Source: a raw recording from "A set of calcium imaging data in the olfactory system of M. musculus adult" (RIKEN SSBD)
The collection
In vivo two-photon GCaMP imaging of the adult mouse olfactory system (sensory neuron cell bodies, their axon terminals in glomeruli, and mitral/tufted cell dendrites and cell bodies), made to compare activity during nasal airflow and during odors.

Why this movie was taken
It is trial 2 of a series on field "anterior1" with nasal airflow at rates 50, 100 and 300; here 100 (probably mL/min). It shows mitral/tufted cell dendrites in olfactory bulb glomeruli of a living mouse. GCaMP variant and mouse line are not recorded. Both panels show the same 509 x 509 µm field, 1.99 µm per pixel. Left: GCaMP fluorescence (gray), brighter when calcium rises. Right: dF/F against the mean of 0-9 s, 4 µm blur: black no change, red +30%, yellow +80%, white +150% or more, blue -25%, cyan -50%. There are 104 frames, 0.429 s apart, 0.0 to 44.2 s from recording start, as a 3-frame running mean. Airflow times are not recorded; onset near 13 s is only inferred from sampled trials, and its end is unknown. Motion and bleaching are uncorrected; single sniffs cannot be resolved, and flicker or banding may be aliasing.

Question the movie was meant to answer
Does calcium in mitral/tufted dendrites change during nasal airflow without a listed odor, and if so where, when and in which direction?

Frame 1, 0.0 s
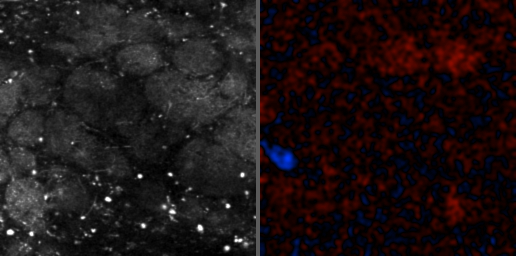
Each rounded territory here is a glomerulus, a ball of neuropil about 50-140 µm across (median near 78 µm in adult mice, PMC12686850), filled with the GCaMP-labelled apical dendritic tufts of mitral and tufted cells. The darker seams between them probably hold unlabelled juxtaglomerular cell bodies and glia. From other work, each glomerulus gathers axons from sensory neurons expressing one odorant receptor. Their glutamate depolarises the tufts, calcium enters and GCaMP brightens, while periglomerular interneurons can inhibit both the axon terminals and the tufts. Sensory neurons vary in mechanosensitivity; reviewed work reports airflow responses in about half of glomeruli at the sensory axons and in about 80% at mitral dendrites (PMC13116878). Airflow alone could therefore drive many glomeruli, and lateral inhibition could quiet others. The experiment tests this without a listed odor.

The bulb is now in its baseline period, well before the inferred airflow onset, and most tufts sit within a few percent of their average calcium. One small glomerulus in a cluster of small ones stands out, about 13% below its own 0-9 s mean and about 20% below at its lowest. Because that mean includes later frames, its tufts probably become more active within the baseline, perhaps through breathing-driven or spontaneous input. Two neighbouring oval glomeruli are 8-9% above their means against about 2% for the whole field, which could be residual activity. Resting brightness differs among glomeruli, but expression and depth affect it as much as calcium does.

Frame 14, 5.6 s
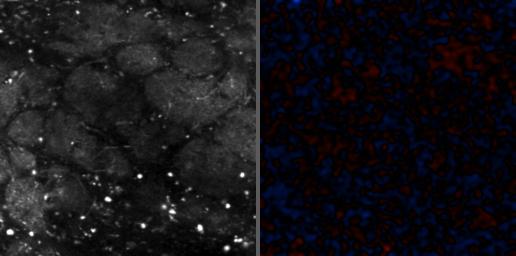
The mitral and tufted tufts of the small glomerulus fired a calcium transient of their own before the inferred airflow onset. They sat 10-16% below their mean until 2.1 s, came up to it by 2.6 s, stood about 17% above it at 3.9 s, fell to 8% below at 5.2 s and are nearly back at it now. This supports the earlier guess of baseline activity. The whole tuft ball brightens while its neighbours stay within 2-3%, and the tissue is laterally still, which argues against motion and for shared drive within one glomerulus. In other work, sensory input, external tufted cell bursting, gap junctions and glutamate spillover synchronise sister cells; which acts here is unknown, and a breathing-linked fluctuation sampled too slowly is also possible.

The excess in the two oval glomeruli fell from 8-9% to 1-2% within 0.9 s. A weaker field-wide elevation faded over the same frames, but the ovals exceeded it about fourfold, so part of their change was probably local activity running down and not only a recording-start effect. At 5.6 s most of the bulb field is quiet, so any airflow response must exceed spontaneous swings like this one.

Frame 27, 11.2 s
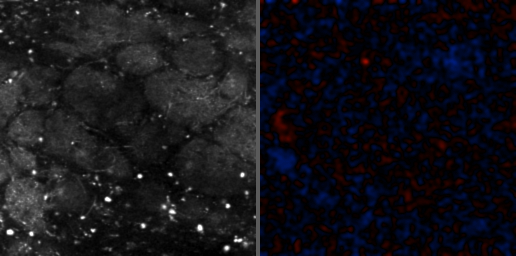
The tufts of the small cluster glomerulus, the one active at 3.9 s, produced another brief calcium transient. They went from about 2% below their mean at 5.6 s to 17% above it at 6.4 s, and were down to 4% by 7.3 s. A weaker rise to about 6% followed at 9.4 s, and they are now about 6% below their mean. Recurrence every 2.6-3 s suggests repeated bursts of shared input or external tufted cell bursting. It could equally be breathing: imaging at 2.3 frames per second would fold a rhythm near 2 or 2.7 Hz into a slow swing of about 3 s.

An adjacent round glomerulus changes by only 2-3% throughout, close to noise, so it shows no matching burst and coupling between these neighbours is loose at most. The larger oval glomerulus has stayed 3-5% below its mean in most frames since 6.4 s. Weaker tonic drive or inhibition could explain this, though slight focal drift could too.

Most tufts remain quiet, with no coordinated change that would indicate an airflow response yet.

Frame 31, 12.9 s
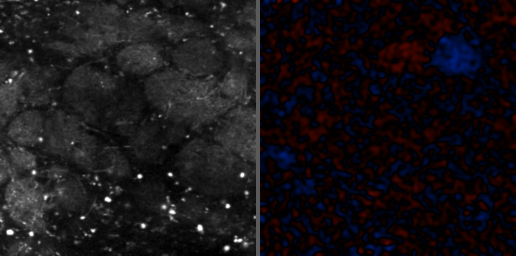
The tufts of two neighbouring oval glomeruli are drifting in opposite directions, though weakly. The larger one, already 3-5% below its mean, reaches about 6% below from 12.0 s and stays there, while the tufts beside it rise 3-5% over the same frames. The dip fills one glomerulus up to its border and the tissue is laterally still, which weakens the drift explanation. Less sensory drive or more periglomerular inhibition could lower its resting calcium. Inhibition by the rising neighbour is possible, but the larger glomerulus was low before that neighbour rose, so this is only a guess.

The small glomerulus dipped further on its own schedule, to 10-12% below its mean at 11.6-12.0 s, and has mostly recovered by 12.9 s, so it is still fluctuating.

The opposing shift precedes the inferred 13 s onset by more than the running mean should smear, so attributing it to airflow is premature; spontaneous or breathing-linked change remains possible.

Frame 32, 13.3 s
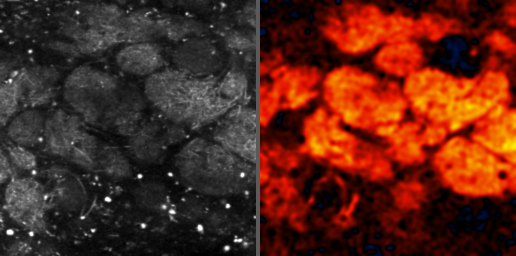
Calcium rises almost simultaneously in the mitral/tufted tufts of most glomeruli, fitting the inferred airflow onset. Within one frame responders go from near baseline to roughly 30-50% above it, across most of the field. The running mean spreads each sample over three frames, so the first underlying step was probably two to three times larger, about 90-140% in the strongest glomeruli. Glomerular borders and dark seams confine the rise, and bright puncta stay steady, arguing against a change in illumination. Airflow probably drives sensory neurons of many receptor types together, through mechanical stimulation or trace odorants, and their glutamate depolarises the tufts. A chance deep sniff or arousal is unlikely, because repeat trials on this field start within a frame of the same time.

Responses are selective. The larger oval glomerulus stays about 1% below its mean, up from 6% at 12.9 s, while the one beside it climbs to about 33%. Two round glomeruli and a dim territory bordering the large active one reach only 3-6%. Weak sensory drive or interglomerular inhibition could spare them. Thin curved processes around one flat glomerulus also brighten by nearly 20%, probably dendrites of cells serving active neighbours.

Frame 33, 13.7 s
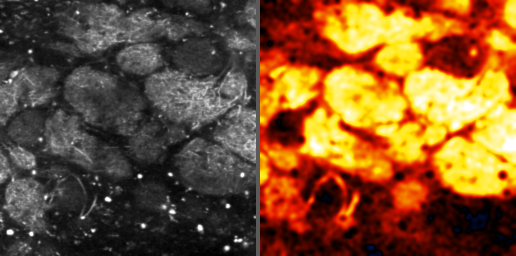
The mitral/tufted tufts of responding glomeruli gain calcium together, going from about 30-50% above baseline to roughly 80-110%. The running mean smears a step over about three frames, but undoing it shows calcium climbing again in the second sample, to nearly double the first in the large territory, so the rise takes two samples, close to 1 s. Continued sensory drive, recruitment of more input and GCaMP rise time could all contribute. The pattern holds while its amplitude grows, as expected if many sensory inputs were recruited together with different strengths: some weaker glomeruli reach only about 35-45%.

The larger oval glomerulus goes from 1% below its mean to about 15% above it. The seam beside it rises twice as much, to about 31%, so light scattered from active neighbours could account for all of this without any excitation. One small spot inside it climbs above 50%, probably a process or cell body belonging to another circuit. Two round glomeruli remain near 6-12%, though the curved processes around one keep brightening, so sparing persists despite stronger surrounding activity.

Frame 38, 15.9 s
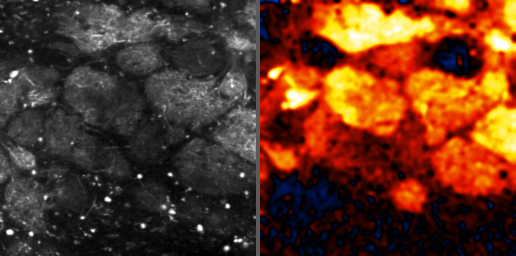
The mitral/tufted tufts pass their shared calcium peak and separate into brief and sustained responses. The strongest average 120-145% above baseline at 14.2-14.6 s, with much of their neuropil at 150% or more, then decline; the large territory holds its peak until about 15 s. By 15.9 s several central glomeruli are down to about 30-60%, while the large territory still holds roughly 100% and another at the field's edge about 80%. A small patch also stays near 110% as the neuropil around it dims, so it may be a separate glomerulus or tuft group. Such unequal decay is hard to explain by GCaMP kinetics alone; sensory adaptation and GABAergic feedback probably curtail some glomeruli more than others. If airflow has already stopped, loss of drive would contribute.

The larger oval glomerulus rises to about 30%, less than the seam beside it, then returns to about its mean with its centre slightly below while neighbours remain active. The round glomerulus with curved processes undershoots by 3-4% from about 15 s, and its more excited neighbour follows as those processes fade. Lateral inhibition or reduced sensory drive could cause these small dips, though a focal shift remains possible.

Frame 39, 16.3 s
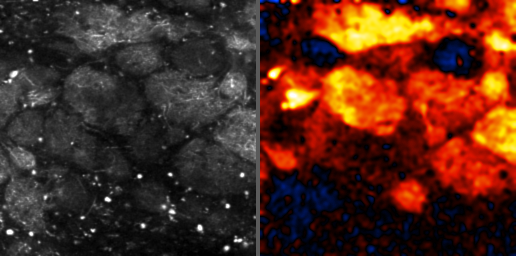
The mitral/tufted tufts keep losing calcium, and the split between brief and sustained responders widens. In one frame, the glomerulus on the far side of the oval pair from the large active territory drops from about 50% to 30% above baseline, and the small oval one from about 35% to 20%, each losing some 40% of its rise. The large territory (about 100% to 75%) and the edge glomerulus (about 80% to 58%) lose roughly a quarter, and the small patch only a tenth, staying near 97%. Drive or intrinsic excitability probably persists there, while adaptation and GABAergic feedback trim the others.

The large central responder decays unevenly: one side holds about 64%, the other about 39%. It may comprise two adjoining glomeruli with different inputs, or tufts of different cells within one.

Meanwhile the larger oval glomerulus sinks to about 3% below baseline, and the dim, sparsely labelled territory bordering the large active one to about 4%. The low zone around the curved processes persists at a similar depth. These are small dips beside the excitation; lateral inhibition fits, but withdrawn tonic drive or focal drift could contribute.

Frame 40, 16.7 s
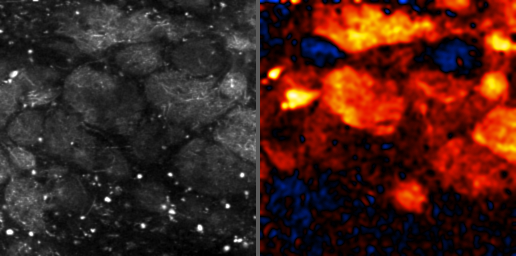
The mitral/tufted tufts continue to clear calcium at unequal rates, now also among structures within one glomerulus. The glomerulus on the far side of the oval pair falls from about 30% to 20% above baseline, but several thin curved strands in it hold roughly 35-45%. These are probably dendritic branches. Cells there may receive different drive, or thicker branches may clear calcium more slowly than fine tuft twigs; less dilution by out-of-focus neuropil could also help them stand out.

The large territory drops to about 53% and the edge glomerulus to about 42%, so their activity was prolonged rather than steady. The small very bright patch (about 84%) and the small round glomerulus (about 53%) lose less, and the isolated small glomerulus hardly changes near 30%, suggesting more persistent input.

The larger oval glomerulus is about 5% below baseline, and the small oval is now near 11% above. Because the dip deepens as excitation falls, slow inhibition or lost tonic drive fits better than inhibition tracking neighbours moment by moment; scattered light from active neighbours, now fading, may also have hidden part of it.

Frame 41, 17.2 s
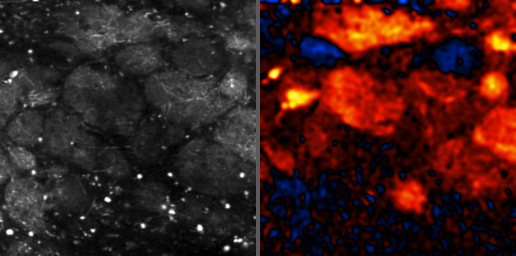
The brief responders are nearing baseline while others hold more of their calcium, so the airflow response is narrowing to a persistent subset. The small oval glomerulus is down to about 6%, with patches slightly below baseline, and the glomerulus on the far side of the oval pair to about 14%, its strands still near 26-36%. Losses of roughly a third to a half in one frame could be mostly calcium clearance and GCaMP decay after input has weakened. The small very bright patch (about 84% to 66%), the small round glomerulus (53% to 41%) and the large territory (53% to 41%) each lose about a fifth. They are therefore decaying too, only more slowly, which suggests waning rather than steady drive. The isolated small glomerulus, at about 27%, is the one that barely falls.

The two sides of the central responder stay unequal, near 34% and 19%. Their ratio has hardly changed since 15.9 s, so they are now clearing calcium at similar relative rates after an earlier divergence, and two glomeruli or two sets of cells remain possible.

The larger oval stays about 6% below baseline across most of its tuft. This fits reduced drive or inhibition acting on the whole glomerulus.

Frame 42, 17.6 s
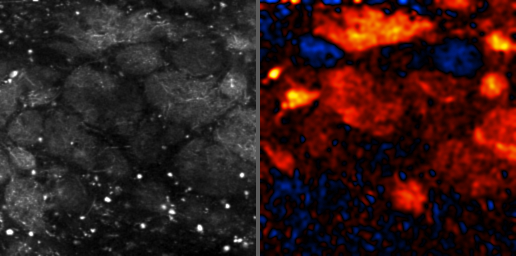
The mitral/tufted tufts are in the late part of their decay, but the ranking is changing. The central responder falls from about 26% to 18% above baseline and the glomerulus on the far side of the oval pair from 14% to 10%, each losing about a third. The small very bright patch (66% to 53%) and the small round glomerulus (41% to 33%) lose another fifth, so they are not holding steady. The large territory now falls least, from about 41% to 37%, and the isolated small glomerulus slips only to about 24%. Since all these tufts presumably carry the same indicator, such different rates point to ongoing input or firing in the slower ones.

The central responder stays brighter on one side, about 24% against 14%, so branches there may get stronger input. The strands in its neighbour dim too but still outlast the surrounding tuft.

The larger oval stays about 6% below baseline and the dim territory about 10%, while the small oval has patches just below. Faint dips also spread among weakly responding neuropil below the central responder; mild post-excitatory inhibition is possible, but they are near noise, and bleaching or drift could contribute.

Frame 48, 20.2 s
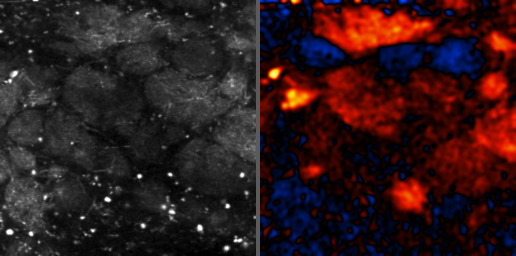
The airflow response is becoming a pattern of sustained, fluctuating excitation beside weak suppression. The decay of the persistent tufts is interrupted: the large territory rises from about 37% to 43% at 18.5-18.9 s before easing to 31%, the small round glomerulus from 27% to 37% and the edge glomerulus from 21% to 28%, both peaking at 19.3 s, and the central responder slightly, from 14% to 16%. The very bright patch stays near 47-53%. Input is therefore continuing and waxing and waning; breathing or pulsed flow sampled too slowly could give such swings.

The small oval glomerulus, strongly excited earlier, is about 1% below baseline at 18.9 s and about 3% below by 19.3-20.2 s, next to the larger oval at 8-9% below. Its excitation-then-dip fits slow GABAergic feedback or adapted sensory drive, but it is small enough that bleaching or focal drift could matter. The dim territory stays about 9% below.

The spontaneously active cluster glomerulus loses its roughly 20% rise by 18.9 s and then dips slightly. Close by, a small spot brightens from 19.3 s to about 18%, probably a local process or tuft. The textured glomerulus below stays about 4% low across its area, making noise alone less likely there.

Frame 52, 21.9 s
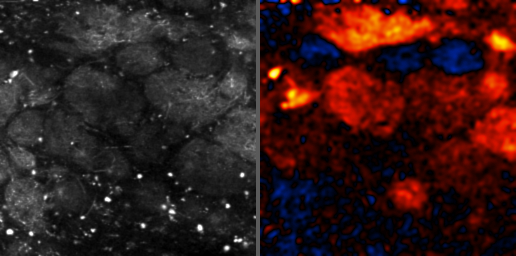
The mitral/tufted tufts swing up again together, so the sustained response carries a repeating fluctuation and not just slow clearance. A small tuft group beside the larger oval climbs from about 28% at 20.2 s to 48% at 21.5-21.9 s, and the large territory from about 31% to 41%. The edge glomerulus, central responder and small round glomerulus bottom out at 21.0 s (about 16%, 11% and 16%) and are rising. Two cycles are now visible, nearly 3 s apart. Glomeruli at the same level of the scan swing together, and those scanned later in each frame peak steadily later, about 2.5 s across the field. That lag is what a rhythm near 2 Hz would produce when each row is sampled once per 0.43 s frame. Breathing or pulsed airflow at about that rate, entraining sensory input, is therefore more likely than separate slow bouts, and the staggered timing is not evidence of different circuit kinetics.

The isolated small glomerulus falls from about 26% to 19%, and the local spot in the cluster has faded, so it was transient.

The larger oval stays about 7% below baseline and the small oval about 2%, without following their neighbours' swings clearly, consistent with slow inhibition or reduced tonic drive.

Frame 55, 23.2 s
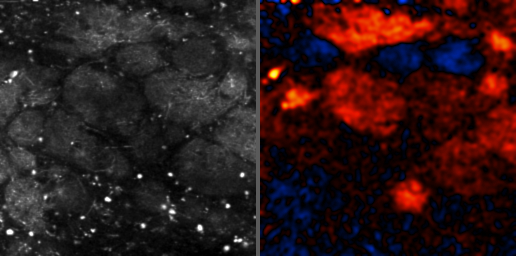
The mitral/tufted tufts pass another crest of the shared fluctuation, in the same order as before. The tuft group beside the larger oval falls from about 48% to 32% above baseline, mostly by 22.8 s, and the large territory eases from 39% to 29%. The edge glomerulus, small round glomerulus and central responder first rise a little more, to about 27%, 32% and 21% at 22.3-22.8 s, then drop to about 15%, 22% and 16%. The stagger again follows the order in which rows are scanned, so it probably reflects one fast rhythm, near 2 Hz, and not drive or feedback ending at different times in each glomerulus.

The isolated small glomerulus seems to move the other way, recovering from about 18% to 23%. It lies among the rows scanned later, where the slow swing lags, so the same rhythmic drive can explain it without separately timed input.

The larger oval stays about 8% below baseline, while the small oval's dip deepens slightly, from 2% to 4%. Suppression persists as excitation wanes, again favouring slow inhibition or reduced tonic drive; drift or bleaching could still contribute.

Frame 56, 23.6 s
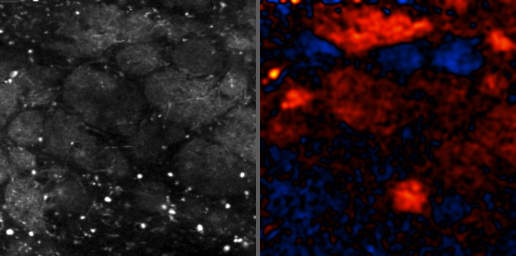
The mitral/tufted tufts lose calcium together, beyond what their earlier swings produced. In one frame the small round glomerulus falls from about 22% to 10% above baseline, the central responder from 16% to 9%, and the edge glomerulus from 15% to 8%, each losing about half. The very bright patch drops from 37% to 26%, the large territory from 29% to 22%, and the tuft group beside the larger oval from 32% to 25%. A trough of the roughly 3 s swing is due near 24 s, but these tufts are already below their troughs near 21.0 s, so the underlying drive has probably weakened as well; growing feedback inhibition is also possible.

The isolated small glomerulus holds about 23%. This unevenness argues against bleaching or a field-wide brightness change. It may be in a different part of the swing, or keep its own input.

The larger oval stays about 8% and the small oval about 4% below baseline as the central responder beside them fades, so their suppression does not visibly relax with that neighbour's activity. Slow inhibition or reduced tonic drive still fits.

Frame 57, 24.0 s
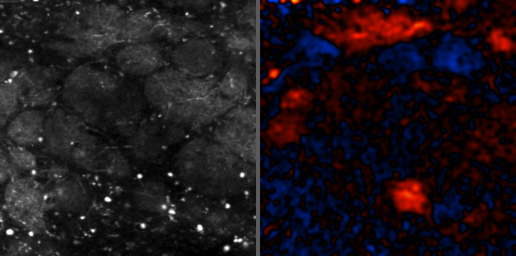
The mitral/tufted tufts that fell together in the last frame have now lost nearly all their remaining calcium. The central responder drops to about 2% above baseline, the small round glomerulus to zero and the edge glomerulus to about 4%. The large territory and tuft group now join in, from about 22% to 14% and from 25% to 17%, and the very bright patch halves from 26% to 12%. All are far below their troughs of about 3 s earlier, so withdrawal of the common drive is more likely than another trough of the same rhythm.

Not every circuit follows. The isolated small glomerulus holds about 22%, and a round glomerulus on the opposite side of the central responder from the small round one, which has crept up since about 20.6 s, stays slightly and more evenly active at about 8%, while the tuft patch beside it weakens. Separate drive or local feedback probably sets their timing.

The larger oval and the dim territory remain about 8% low and the small oval about 4%, so their suppression outlasts the excitation around them.

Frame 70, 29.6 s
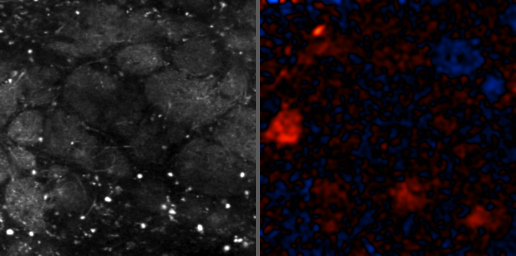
The airflow-driven state collapses. The large territory's mitral/tufted tufts, about 14% above baseline at 24.0 s, are at 3% by 24.5 s and at baseline by 24.9 s, with the tuft groups beside the larger oval and beside the round glomerulus close behind. Repeat trials at this rate collapse within a frame of the same time, about 10 s after the response began, so timed airflow offset is the likely cause.

Suppression then lifts unevenly. The small oval is within 2% of baseline by 24.9 s and the dim territory by about 26 s, after which the dim territory overshoots to about 5% above. The larger oval recovers only from 8% to 4-5% low. This fits inhibition wearing off, with some rebound.

Other tufts activate as the drive ends. The round glomerulus climbs gradually from about 8% to 18%, a delayed rise that recurs in the repeats, perhaps through disinhibition or rebound. A small glomerulus on the far side of the isolated one from the cluster reaches about 15% near 25.8 s and fluctuates. The isolated small one fades slowly to about 9%. A small spot near the dim territory brightens from 25.3 s to about 30%; a focus shift is possible.

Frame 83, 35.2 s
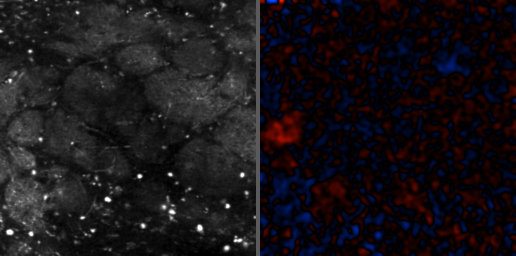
The mitral and tufted tufts are settling back toward baseline, with one clear holdout. The round glomerulus eases from about 18% to 11% above baseline by 31.8 s, recovers to 15% at 33.9 s, then falls to about 9% at 35.2 s. It stays up about 10 s after the apparent loss of drive, far longer than GCaMP decay should last, and it rebounds within that time, so its own input, disinhibition or self-sustained firing is likelier than slow clearance.

Two other small glomeruli that were about 10% above baseline fade unevenly: one is gone by 32.6 s and briefly returns to about 5%, while the isolated one slips from 9% to about 4%. The small spot near the dim territory falls from about 30% to 9% by 31.3 s; it was transient, and focus could explain it.

The larger oval's suppression shrinks with wobbles, from about 5% low to only 1-3%, consistent with inhibition wearing off or tonic drive returning. A strand-like area above the round glomerulus dips about 3% from 32.2 to 34.3 s and then recovers; local withdrawal of input is possible, but a change this small could be a slight tissue shift.

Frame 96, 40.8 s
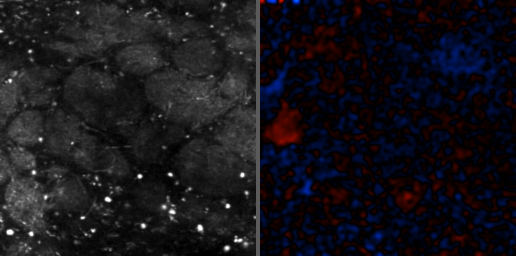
The bulb has returned to local, spontaneous-like activity, with single glomeruli fluctuating independently. A small cluster glomerulus, the one active before airflow, dips to about 13% below its mean at 36.9 s, recovers to 3% low, dips again to 12% low at 39.1-39.5 s and is 4% below it at 40.8 s. The roughly 2.5 s spacing resembles its baseline swings, so intermittent or breathing-linked input, possibly aliased, is likelier than lasting airflow suppression.

The adjacent round glomerulus sinks to about 6% above baseline at 36.1-36.5 s, then climbs back to 13% by 38.6 s before easing to 9%. This rebound rules out slow calcium clearance alone and favours renewed input or firing. It is low during the small glomerulus's first dip but higher during the second, so simple mutual inhibition does not fit. The small spot near the dim territory also returns briefly, to about 16% at 38.2 s.

The larger oval's dip widens again to most of its tuft, about 5-7% low. The earlier reading of its recovery was therefore premature; fluctuating tonic drive fits better than inhibition simply wearing off, though drift or bleaching may contribute.

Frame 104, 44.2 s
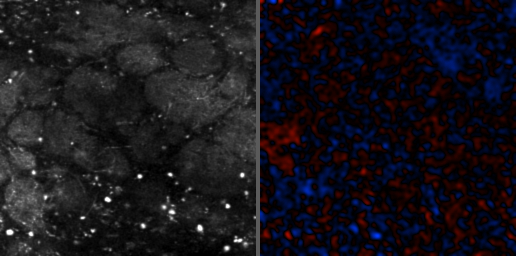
The small cluster glomerulus fires another calcium transient of its own, so its spontaneous-like activity persists to the end of the trial. Its mitral/tufted tufts go from about 7% below their mean at 41.2 s to about 14% above it at 42.5-42.9 s, then fall to 6% by 43.8 s. Size and duration are close to the pre-airflow transients of about 17%, so intermittent shared input or external tufted cell bursting remains likely, with aliased breathing possible. The adjacent round glomerulus fades to about 5% at 41.2 s and stays at 3-6%, showing no matching burst; the two are at most loosely coupled.

The larger oval remains 4-6% low and patchy, and the small round glomerulus near it dips to about 6% below at 42.5 s. Fluctuating drive fits, though drift or bleaching could contribute.

Overall, dendritic calcium rose widely but selectively near 13.3 s, stayed up in a subset for about 10 s, and fell only slightly, by less than about 10%, in a minority of glomeruli. Airflow is the likely cause although its timing is not recorded, and the larger oval's dip began beforehand.

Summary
Mitral and tufted cell tufts receive glutamate from sensory axons within glomeruli, while local interneurons restrain both. GCaMP reports the resulting dendritic calcium. From 0 to 12.9 s most tufts were quiet, but one small glomerulus produced repeated transients of up to about 17%, and the larger oval glomerulus drifted to about 6% below its mean. At 13.3 s most glomeruli gained calcium almost together, the strongest averaging 120-145% above baseline by 14.2-14.6 s; a few stayed nearly flat. The response then split: some tufts cleared most of their calcium by about 17 s, while others held 10-50% until about 23 s. Their sustained activity swung with a roughly 3 s period whose phase shifted along the scan, as expected from a rhythm near 2 Hz (breathing or pulsed flow) sampled too slowly. The larger oval and a dim territory sat 6-10% below baseline during this period, and the small oval 3-4% after its own excitation. Excitation collapsed between 23.2 and 24.9 s, probably when drive ended. Suppression then lifted unevenly, one round glomerulus became active late, and spontaneous-like fluctuations continued to 44.2 s. Unequal sensory drive, adaptation and GABAergic feedback probably shaped these differences.

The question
Yes, with limits on cause. Dendritic calcium changes without a listed odor. Frames at 13.3-14.6 s show a broad, selective increase confined to glomeruli, and 17-23 s shows sustained activity in a subset. Decreases are fewer and far smaller, at most about 10%: the larger oval and dim territory by 16-17 s, and the small oval by 19.3-20.2 s. Most activity ends by 24.9 s. Five other trials on this field start within a frame of the same time, and all three repeats at this rate also collapse near 24 s. A chance deep sniff or spontaneous arousal is therefore unlikely, and an externally timed stimulus lasting about 10 s fits; trace odorants in the air stream remain possible. Reviewed work also finds airflow responses in most mitral dendrite glomeruli (PMC13116878). The dim territory's dip recurs in the repeats at this rate, but the larger oval's began before 13.3 s and is much weaker there, so airflow need not have started it. In single trials at other rates the initial peak was similar, while the sustained phase was nearly absent at 50 and stronger at 300; more trials are needed to establish rate dependence.

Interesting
1. The sustained swings peak at the same time in glomeruli scanned together and up to 1.5 s later in those scanned later. A rhythm near 2 Hz seen through 2.3 frames per second predicts this lag, and the repeats at this rate share it. I am fairly confident of the aliasing, less so whether breathing or pulsed flow drives it. Faster imaging with respiration and airflow recorded would tell.

2. The round glomerulus across the central responder was nearly flat at 13.7 s, crept up to about 8% by 24 s, reached 18% near 29 s and partly persisted. Every other trial opened shows a similar late rise, of 15-34%. I am confident that it follows the stimulus, but not whether disinhibition, rebound or delayed input causes it. Varying airflow duration while recording its sensory terminals would help.

3. A small cluster glomerulus fired transients before and after the main response, often 2.5-3 s apart. This could reflect external tufted cell bursting or aliased breathing. I am confident of the fluctuations, unsure of the rhythm. Faster imaging with respiration recording, then nostril occlusion, would separate these.

